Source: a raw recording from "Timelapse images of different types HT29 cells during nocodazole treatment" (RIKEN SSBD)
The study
HT29 human colon carcinoma cells, which form apical cell-cell junctions poorly, were filmed while nocodazole depolymerised their microtubules. The collection has seven recordings: DIC over 95 min, a 25 h DIC pair, and spinning-disc confocal movies of myosin light chain, F-actin and a RhoA FRET biosensor.

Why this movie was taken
It is the no-knockdown control for a matching movie of cells depleted of alphaE-catenin, a cadherin-actin linker, by siRNA. The archive's two Lifeact titles are swapped; the condition given here follows the paper and the acquisition names. Greyscale is Lifeact-EGFP, which labels F-actin; unlabelled neighbours are invisible. Nocodazole dose is inferred as 10 µM. Spinning-disc confocal, 60x oil, 37 °C; single plane or projection unknown. 33 frames, 2 min apart by the archive's interval, 0 to 64 min after the first frame; 0.108 µm per pixel. Drug addition time is not recorded; it is inferred to be within the first few frames, where the field shifts slightly. Cropped, enlarged 2x, fixed contrast with gamma 0.6, no bleaching or drift correction, so brightness and position need caution. Nobody selected the recording for its content; it may be uneventful.

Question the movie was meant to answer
Does F-actin distribution or the outline of the labelled area change during nocodazole treatment without alphaE-catenin knockdown, and if so, when and where?

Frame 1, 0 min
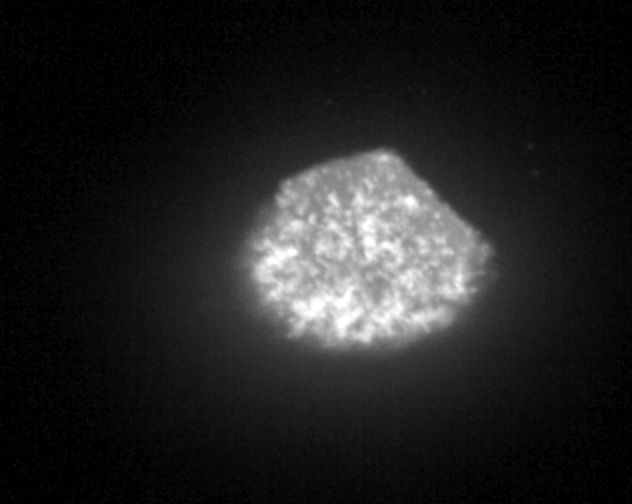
The system is the actin cortex of HT29 carcinoma cells. In a well-joined epithelium, E-cadherin couples through beta- and alphaE-catenin to an actomyosin belt near the apex, and tension on that belt keeps junctions straight and sealed. HT29 cells assemble this belt poorly. Nocodazole removes microtubules, which in other cells frees the RhoA activator GEF-H1 (PMC2808253), so RhoA and its kinase ROCK raise myosin II contractility. Here alphaE-catenin is intact, so the movie asks whether any added tension reorganises F-actin and the cell's borders.

At the start, Lifeact reports F-actin scattered over the surface rather than gathered at the edge. An area about 26 by 21 µm, probably one well-spread cell, carries short, irregular clumps and ridges, densest toward its rounded side; these are probably clustered microvilli or small folds seen face-on, though basal actin patches cannot be excluded without knowing the focal plane. No continuous peripheral actin belt is visible. Two borders are fairly straight and meet at a corner with a small actin-rich spot, as expected where unlabelled neighbours press or adhere, while the opposite margin is rounded and diffuse, perhaps because the cell curves out of focus. I take this as the near-untreated baseline, since the drug probably arrives within the next few frames.

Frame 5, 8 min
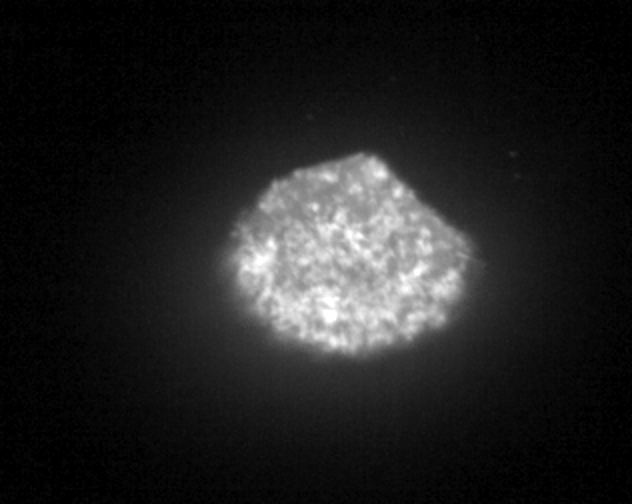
The cell keeps turning over its surface actin without yet contracting. Lifeact clumps merge, break up and reappear within 2 to 4 min: a central ridge, elongated at 0 and 2 min, becomes a compact clump by 4 to 6 min and has largely dispersed by 8 min, while clusters on the rounded side last longer but change shape. This pace fits microvilli or small folds that assemble, sway and regroup, as microvilli do on other epithelial cells, though it does not exclude basal patches. The clumps look somewhat finer and more evenly spread by 8 min, but a slight focus change could do the same.

The outline stays nearly the same size, and the corner and its two borders persist; the cell's displacement is mostly shared by the background specks, so it is not migration. No peripheral belt has formed. If nocodazole is already present, microtubule loss or the RhoA response may be too recent to raise tension visibly.

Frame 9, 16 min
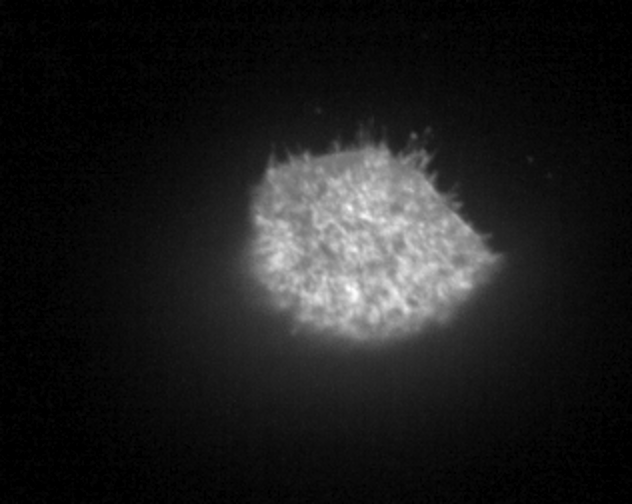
The cell is now sending out actin-rich spikes along the borders where neighbours probably lie, while its surface actin becomes more even. One spike about 2.5 µm long stands beside the original corner at 10 min, a small cluster by 12 min, and by 16 min spikes up to about 3 µm long fringe both borders. The border hardly retreats, so filopodia or lateral microvilli reaching over or under a neighbour fit better than retraction fibres left by a withdrawing edge.

Over the same minutes the large clumps give way to a finer mesh, as coarse clumping loses about a fifth of its contrast. The change starts abruptly: between 8 and 10 min the surface pattern alters more than over any earlier 2 min step, together with a field shift. Drug arrival could do this, but so could a refocus onto a slightly different plane, which might also reveal spikes already there. The original corner blunts, while sharper corners form at the far ends of its two borders, perhaps from local pulling at attachments. RhoA acting through formins and myosin could link these changes, but that is a guess. The labelled area barely changes and no peripheral belt forms, so whole-cell contraction is not evident.

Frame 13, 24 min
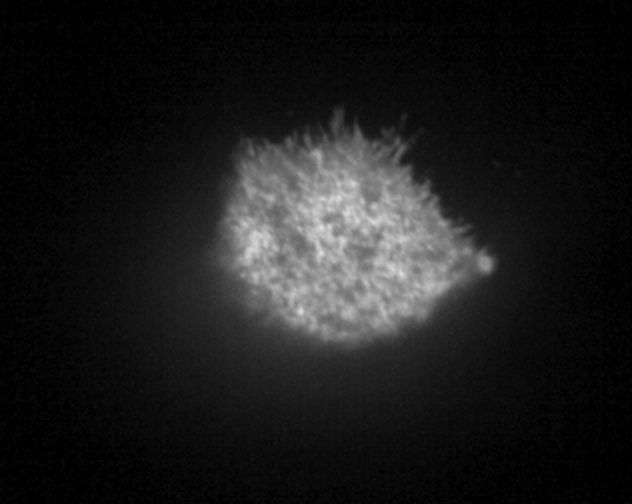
The cell is covering its neighbour-facing borders with actin-rich spikes and has produced its first bleb-like protrusion. At 16 to 18 min fairly smooth edges still lay beneath the spikes; by 20 to 22 min spikes and slanting ridges largely obscure them, and both borders become ragged. Continued filopodial or microvillar growth would do this, as would a plane or tilt change that brings the upper surface into view, so loss of a straight junction is not established.

Between 22 and 24 min a round, Lifeact-positive knob about 1.7 µm wide appears at the sharp corner, beyond a narrow neck. In other cells, rising myosin tension and pressure can push membrane off weak cortex, and actin then reassembles beneath it; microtubule loss triggers such blebbing through ROCK in T cells (PMC2808253). A bleb here would fit the expected GEF-H1/RhoA response, but a swollen spike or retracting attachment is possible. Meanwhile the surface actin settles into a longer-lived pattern: the mesh now changes much less from one frame to the next than at the start, and it coarsens again as actin-poor patches open. The labelled area has grown by about 6% since 16 min, and no peripheral belt forms, so any added tension acts locally.

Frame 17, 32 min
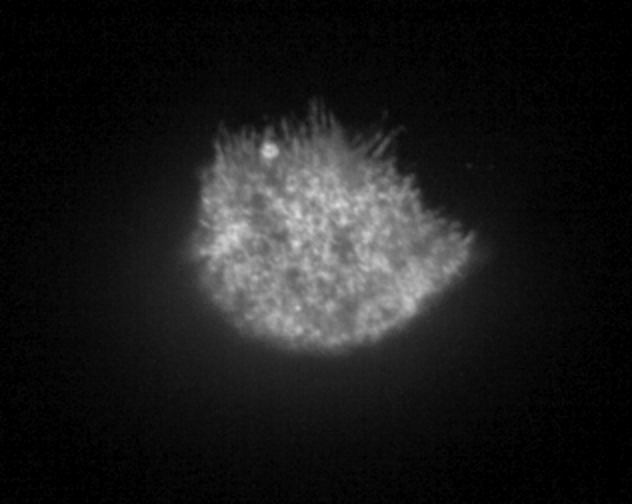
The cell is now blebbing repeatedly at scattered sites and its labelled area is spreading, which together argue for local rather than whole-cell contraction. The knob at the sharp corner shrinks to a bright Lifeact spot about 1 µm wide by 26 min and is gone by 28 min, strengthening the bleb reading, while another knob appears briefly on the rounded margin at 26 min. At 30 min a hollow F-actin ring about 2.3 µm wide lies among the spikes, and by 32 min it is smaller, filled and brighter. A bleb whose actin shell reassembles and then contracts through myosin would do this. In the matching alphaE-catenin-depleted cell, similar rings and bright spots lie among unmistakable blebs, though an actin-coated vesicle could look similar. Raised RhoA/ROCK activity after microtubule loss is a plausible driver, but this movie does not measure it.

The border spikes persist and stand out as straighter, partly parallel bundles, some 4 to 5 µm long. The sharp corner broadens into a spiky edge and moves nearly 3 µm farther from the rounded margin, and the labelled area grows by about 15% in 8 min. The cell may be spreading over or under its neighbours. Part of the gain comes in one step with a field shift and dimming at 26 min, so a focus change may contribute. No peripheral belt forms.

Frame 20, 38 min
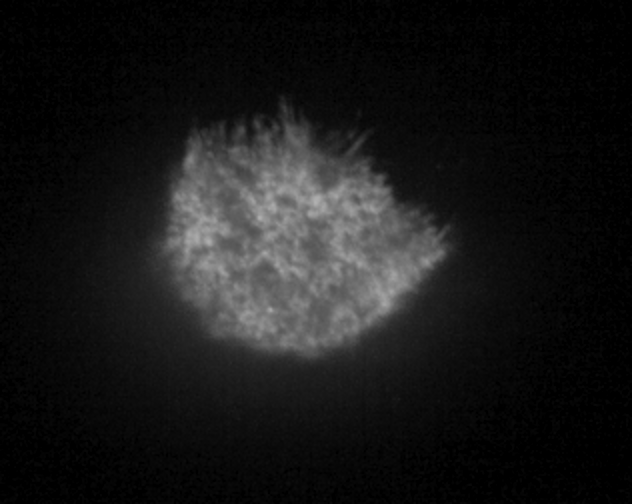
The cell completes one bleb-like cycle, begins a smaller one, and keeps its surface actin in a coarse, slowly changing network. The F-actin shell among the spikes shrinks to a spot about 1 µm wide by 34 min and is gone by 36 min. From hollow ring to disappearance takes about 6 min. That sequence favours a retracting bleb, though an actin-coated vesicle leaving the plane is still possible. A second knob swells at a border corner at 34 min and flattens over the next 4 min.

Across the surface, Lifeact ridges wind between actin-poor patches, mostly 1 to 2 µm wide. Much of this pattern was already present at 30 to 32 min, and it coarsens only a little further, so the earlier evening-out has been reversed gradually. Myosin pulling microvilli or folds together could do this, but so could ordinary regrouping or a slight focus change. The overall dimming may be bleaching or focus, so it does not show actin loss.

The spikes persist, although one of the paired slanting bundles fades. The labelled area still grows, by about 4%, much more slowly than between 24 and 32 min; the cell's displacement is shared by background specks. Whole-cell contraction and a peripheral belt remain absent.

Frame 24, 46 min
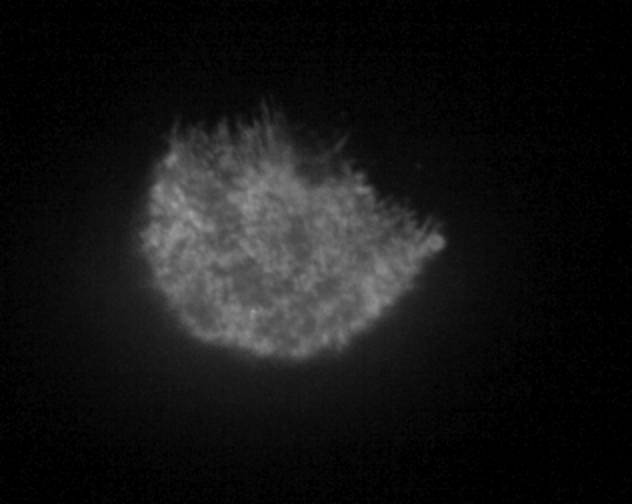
The cell continues blebbing at its corners, now with one cycle finishing before another appears. A knob with a ring-like Lifeact edge, nearly 2 µm wide, swells at 40 min at the corner between the rounded margin and the spiky border, where a smaller one flattened at 34 to 38 min, then shrinks to a small bright spot by 42 to 44 min. At 44 min a small hooked, partly ring-like structure appears among the tallest spikes and is gone by 46 min. At 46 min a round knob about 1.8 µm wide stands at the opposite sharp corner, where the first formed at 24 min. This recurrence suggests weak cortex or concentrated pulling at corners, plausibly under RhoA/ROCK-driven myosin tension.

The surface network stays steady: several actin-poor patches keep their places for 8 min while finer ridges rearrange around them. Between the two spiky borders, however, spikes fade and the notch looks deeper at 46 min. That frame is also dimmer and blurrier overall, so focus could explain the change as well as local actin loss. The stronger whole-cell dimming at 40 min reverses by 42 min, so it is not actin loss either. Apart from the knob, the outline has nearly stopped growing. With no whole-cell shrinkage or peripheral belt, remodelling remains local.

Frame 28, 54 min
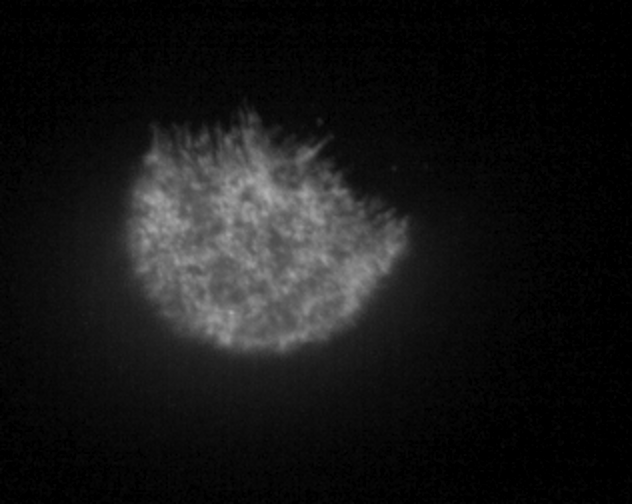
The cell retracts one corner bleb and makes another bleb-like structure among the spikes, while the actin-poor notch fills in. The knob at the sharp corner shrinks to about 1.4 µm by 48 min and is gone by 50 min, leaving a blunter corner. A rounded, partly ring-like Lifeact structure about 2 µm wide appears among the tallest spikes at 50 min, at the site of the hooked structure seen at 44 min. It is smaller and brighter by 52 min and no longer distinct at 54 min. These short lifetimes fit weak cortex that bulges and is then repaired by actin and myosin, and the return to one site suggests a second weak spot besides the corners, although RhoA activity remains unmeasured.

Between the spiky borders, F-actin returns to the notch by 52 to 54 min beside a persistent slanting bundle, so the deepening at 46 min was reversible, whether through actin turnover or focus. Relative to background specks, the rounded margin lies about 1 µm inward of its 46 min position. About half of this undoes an outward shift in the blurred 46 min frame. Mild rounding under tension is possible, but bleb loss and focus could explain this, and no peripheral belt forms.

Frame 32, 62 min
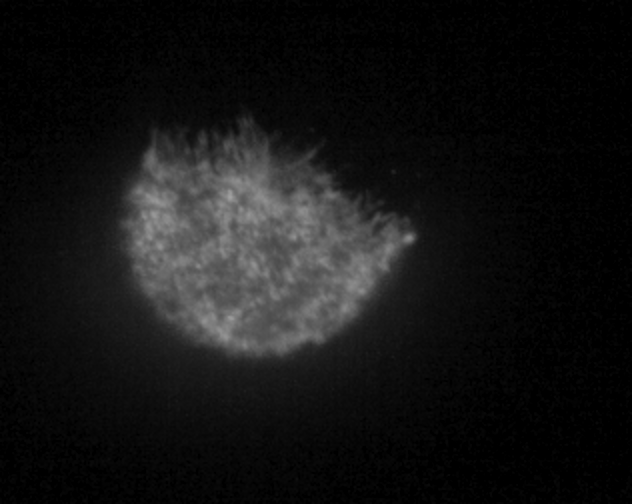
The cell's sharp corner completes the clearest bleb-like cycle so far. With no knob visible at 56 min, a hollow F-actin shell about 2.7 µm wide stands there at 58 min. It collapses into a cap about 1.7 µm wide and nearly twice as bright by 60 min, and a spot about 1 µm wide by 62 min. Compaction of the shell's actin would explain the brightening as it shrinks, probably through myosin. The 4 min collapse is slower than the 1 to 2 min described for bleb retraction in other cells (PMC4632591). Since 24 and 46 min brought knobs at this corner too, local cortex weakness or concentrated tension is likely, with RhoA/ROCK a plausible but unmeasured driver.

Between the spiky borders, the dense surface mesh thins or draws back by 60 min and recovers only partly by 62 min, leaving long, fainter spikes whose tips hardly move. Some spikes here could therefore be retraction fibres, though a focus or tilt change could look similar. The slight inward shift of the rounded margin noted at 54 min does not continue, and the labelled area stays within a few per cent, so sustained whole-cell contraction is not supported, and no peripheral belt forms.

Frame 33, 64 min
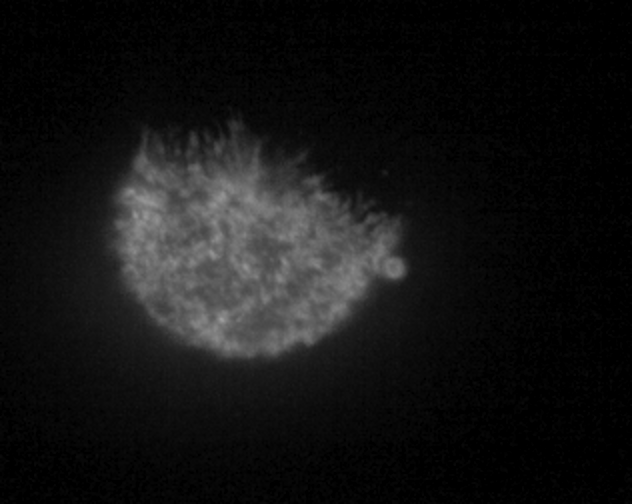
The cell finishes retracting one bleb and raises another next to it. The small Lifeact spot left at the sharp corner at 62 min is gone. About 3 µm away, on the rounded-margin side of that corner, a round knob about 2.3 µm wide now protrudes with a ring-like F-actin edge. The membrane probably bulged and regained an actin shell within 2 min. The shift in site suggests a weak or tense stretch of cortex around the corner rather than one fixed defect, although the earlier remnant could have moved and re-expanded.

The spikes persist, with the slanting bundle fainter, and the surface network keeps its main actin-poor patches. The cell's displacement matches a background speck's shift, so the margin has not retracted.

Over 64 min, this alphaE-catenin-containing cell thus shows border spikes, a surface actin pattern that slows and coarsens, a labelled area about a fifth larger than at the start, and repeated blebbing from 24 min, without sustained contraction or a peripheral belt. Local RhoA/myosin activation by nocodazole is plausible, but without an untreated comparison the drug's role remains unproven.

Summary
The cell's actin cortex generates tension through myosin II. E-cadherin and the catenins pass that tension to neighbours. In other cells, nocodazole activates RhoA, partly by freeing GEF-H1, and drives blebbing through ROCK (PMC2808253), but none of these is measured here. At 0 min, Lifeact-marked F-actin forms short surface clumps, probably microvilli or folds, and two borders are straight. The clumps regroup within 2 to 4 min and become a more even mesh by 16 min, after an abrupt pattern change between 8 and 10 min that may be partly a refocus. From 10 to 22 min, actin spikes appear along those two borders, which probably face neighbours, and largely obscure their straight edges. From 24 min, bleb-like knobs come and go, often at corners. The clearest goes from a hollow shell 2.7 µm wide to a 1 µm spot between 58 and 62 min, as expected when cortex reassembles and contracts. Between 18 and 38 min, the surface mesh gathers into ridges around actin-poor patches, and its turnover slows markedly. A new knob stands beside the sharp corner at 64 min.

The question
The movie answers this partly. F-actin distribution changes: clumps at 0 min, a more even mesh and border spikes at 16 min, a coarser, steadier network by 38 min, and repeated blebs through 64 min. The outline changes too. Its straight borders become ragged, and the labelled area holds near 400 µm² until about 20 min, rises by about a quarter by 38 min, and stays about a fifth above the start. Its span, spikes included, grows from about 26 by 21 µm to about 31 by 25 µm at 38 min. The sharp corner and spiky borders advance, while the rounded margin hardly moves after 10 min. This argues against sustained shrinkage, though spreading, flattening and a focus change cannot be separated. No peripheral actin belt forms.

The matching alphaE-catenin-depleted cell starts rounder, blebs from 14 min and soon carries many blebs at once, whereas this cell usually shows one or two. AlphaE-catenin may limit blebbing, but with one cell per condition, different starting shapes, no recorded drug time and no untreated control, the movies cannot prove that or assign these changes to nocodazole.

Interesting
1. The cell blebs repeatedly at or near one sharp corner (24, 46, 58 and 64 min), and less strikingly at another corner (34 and 40 min) and among the tallest spikes (44 and 50 min). The cortex there may be weak, or tension may concentrate at an attachment. I am fairly confident of the recurrence, less of the cause. Faster imaging with membrane and myosin markers, with and without a ROCK inhibitor, would test it.

2. Spikes fringe the two probable neighbour-facing borders and largely spare the rounded margin. They could be filopodia exploring a neighbour, retraction fibres or microvilli revealed by tilt. Confidence in the pattern is good; their identity is uncertain. Z-stacks with labelled neighbours and E-cadherin would separate these options, and a formin inhibitor would test whether their growth needs formins.

3. The surface pattern, remade within minutes at the start, later persists: actin-poor patches, mostly 1 to 2 µm wide, hold their places while ridges around them rearrange. Slower microvillar turnover or a stiffer cortex could do this, and the patches may mark microvillus-free surface or organelles pressing on the cortex. Confidence in the slowing is good, but low for its cause, because a shift of focal plane could contribute. Lifeact with a membrane dye, ezrin and organelle markers, in vehicle and nocodazole, would test this.

